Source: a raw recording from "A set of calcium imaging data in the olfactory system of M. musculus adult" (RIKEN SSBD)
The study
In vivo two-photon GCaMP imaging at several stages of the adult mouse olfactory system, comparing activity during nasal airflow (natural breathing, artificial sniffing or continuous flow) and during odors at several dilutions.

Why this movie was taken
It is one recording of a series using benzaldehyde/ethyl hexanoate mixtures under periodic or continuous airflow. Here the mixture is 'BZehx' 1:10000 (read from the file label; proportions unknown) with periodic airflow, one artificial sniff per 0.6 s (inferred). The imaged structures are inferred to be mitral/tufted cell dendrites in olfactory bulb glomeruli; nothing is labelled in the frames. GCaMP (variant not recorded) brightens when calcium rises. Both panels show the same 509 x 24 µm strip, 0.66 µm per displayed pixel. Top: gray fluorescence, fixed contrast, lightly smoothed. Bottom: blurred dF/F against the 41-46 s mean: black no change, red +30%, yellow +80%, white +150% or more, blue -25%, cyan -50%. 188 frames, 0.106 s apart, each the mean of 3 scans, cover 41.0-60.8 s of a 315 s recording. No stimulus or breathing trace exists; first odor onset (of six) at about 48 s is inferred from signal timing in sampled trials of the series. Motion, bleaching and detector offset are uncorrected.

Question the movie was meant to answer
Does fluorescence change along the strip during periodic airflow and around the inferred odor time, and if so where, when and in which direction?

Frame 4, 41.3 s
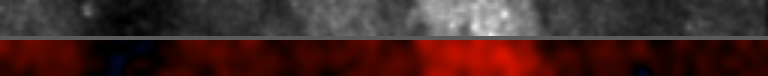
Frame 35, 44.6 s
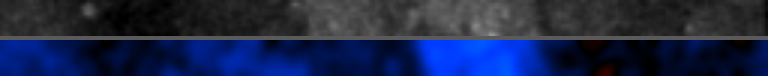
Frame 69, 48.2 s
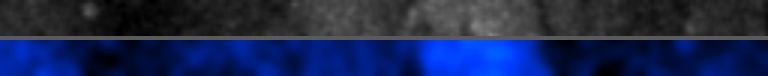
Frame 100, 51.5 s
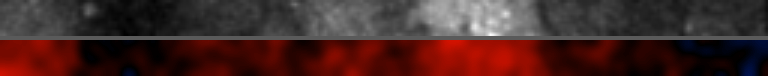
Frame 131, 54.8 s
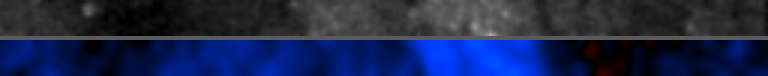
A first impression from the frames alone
One strongly sniff-driven glomerulus is pushed below its sniff trough while both flanking domains are strongly excited. Seen: at 48.8, 49.5 and 50.0 s the tissue on both sides rises well above its mean. The cycling domain between them falls past its usual -25% trough to about -40% or lower, with sharp borders and no crests. Established: light scattered from excited neighbours would raise its signal, so it cannot cause the fall, and interglomerular inhibition of mitral/tufted cells is known. Inference: even the trough contains activity or resting calcium that the mixture removes. Lateral inhibition, presynaptic inhibition of the sensory axons, and receptor antagonism or inverse agonism all remain possible. The reference averages peaks and troughs, so only the part below the trough is new suppression.

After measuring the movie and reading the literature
Smell silences a sniff-driven glomerulus between excited neighbours
In one mouse, a patch of the olfactory bulb that brightens with every puff of air through the nose went dark for about two puffs when an odor mixture arrived, while tissue on both sides lit up; it dimmed again in all four recordings of the same spot, and the cause is untested.

Some needed tests cannot be run: no blank valve switch, no zero airflow, no calcium-independent channel, and only the first of six odor onsets. What follows rests on one domain seen in four presentations.

One 73 µm, glomerulus-sized domain brightens with every artificial sniff. When the odor arrives, tissue on both sides brightens about four-fold and this domain goes dark. Two crests almost vanish, leaving a bump of about 11 units, and the signal sinks to 38, against ordinary troughs of 70.2±3.4, none below 62.5. Full-size cycling then resumes. The drop fills the domain (24 of 24 sub-blocks) and is largest where sniffs act most (r=0.88). A bright speck does not dim and lateral shift is at most 0.3 µm. Averaging and blur could soften such a drop but not create it.

It recurs in all three other movies of the same strip. Under continuous flow there are no sniff troughs, yet the domain dips twice, from 84 to 57 and from 120 to 77, within a frame of its neighbour's peaks. That opposition is firm in one continuous movie (r=-0.85, never reached in ordinary windows) and weaker in the other (r=-0.55 with R1, 12.5% of ordinary windows as low; r=-0.81 with L, 0.7%). In periodic flow the small residual moves with the neighbours, as scattered light or a residual sniff would.

Another result counts against strict specificity. A second sniff-driven domain keeps cycling but weakens, by about 18-34% in the main movie and by nearly half in the second periodic movie. Either it is partly suppressed too, or airflow falls somewhat. Reduced flow alone cannot readily explain the near-total loss here or the dips under continuous flow.

The first reader's observation stands; its reasoning needs correction. The trough is only where the next sniff interrupts a falling signal. With decay measured from ordinary sniffs, omitting two sniffs predicts 13-46 units when 38 is observed, and 16-47 when 52 is observed in the second periodic movie. Cancelling the drive is enough. The missing crests are themselves suppression, and a fall below true rest is not shown.

Mechanism is untested. Inhibition from excited glomeruli fits the speed and recovery; reduced input from the nose fits as well, and suppressed mitral/tufted signals nearly always came with reduced glutamate in PMC8059884. Suppressed glomeruli among excited ones are already published (PMC11908152). What remains is the pairing of sniffed and continuous flow in one glomerulus, which the likely source, Iwata et al. 2017, unread, may already plot.

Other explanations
1. Passive decay after cancelled sniffs: explains the depth, not the cancellation; probably true of the below-trough part, 0.75. In continuous flow tonic signal must also fall.
2. Airflow reduced by the odor valve: for, M weakens by about 18-34% in main and 46-48% in EHXbz Per, and no blank exists. Against, M still cycles while C almost stops, neighbours pulse at sniff rate, and C dips in continuous flow while M stays in its ordinary range. As sole cause 0.05; as a contributor not excluded.
3. Axial movement or focus: against, speck does not dim, lateral shift ≤0.3 µm, drop stops at the border and reverses in about 0.1-0.2 s. No calcium-independent channel, 0.02.
4. Detector undershoot, display scaling, averaging or excerpting: the drop is in the gray panel as well as the dF/F panel. Three-scan averaging and 4 µm blur would soften a drop or leak neighbour brightness in, not create a fall across 70 µm. The dF/F reference (mean of peaks and troughs) exaggerates ordinary 'blue', so I compared with troughs directly. Excerpting could mislead about frequency: only the first of six onsets is shown. 0.02.
5. Scattered neighbour light: can only hide part of the drop; may cause the 49.6 s bump.
6. Receptor antagonism/inverse agonism, presynaptic, intraglomerular or lateral inhibition: not separable here.
7. Hemodynamic absorption: too fast and sharply bordered (inference), 0.01.

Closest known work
Nearest that I opened: PMC11908152, awake-mouse GCaMP6f imaging of M/T glomeruli with excited and suppressed glomeruli in the same field, suppression growing with excitation. Same: suppressed M/T glomeruli among excited ones. Differs, and all that is left as new: the loss is seen against an artificial-sniff rhythm and again under continuous flow, in the same glomerulus, pulse by pulse.
PMC8059884 (opened): M/T calcium suppression is sparse and nearly always accompanied by reduced glutamate; receptor-level and interglomerular causes are discussed. Supplies the main rival mechanism.
PMC6597857 (opened): artificial inhalation; suppression in 9% of MC-odor and 2% of superficial tufted-odor pairs; cites Kollo 2014, Economo 2016 and Díaz-Quesada 2018 for about a third of M/T cells showing odor suppression of ongoing activity. Somatic imaging.
PMC7378796 (opened): sniff-locking of OSNs and M/T cells; cites Iwata 2017.
PMC13116878 (opened): airflow sustains basal glomerular activity.
PMC6367436 (opened): strong lateral inhibition is scarce, about 5% of surrounding glomeruli.
PMC7335155 (opened only at its reference list; abstract): widespread OSN antagonism; cites Inagaki 2020 on OSN inhibition, not read.
PMC6474342 (Economo 2016): not in the open collection; by title and citations possibly closer than any of these.

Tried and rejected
A biexponential sniff-train model left baseline and decay poorly constrained (negative baselines at tau ≥0.3 s), so the simpler decay test of a check was used. Phase-matched onset ordering was rejected as a latency measure. The correlations of C with neighbours in a check (R1 -0.97 and -0.70 in continuous flow; -0.38 and -0.33 in periodic) included the first recovery frame; with it excluded and a null from ordinary windows they are -0.85 and -0.55, and +0.69 and +0.74, so the earlier, stronger figures are dropped. 'M cycles normally during odor' was tested and rejected. A literature search on this exact mixture could not be run (limit reached).

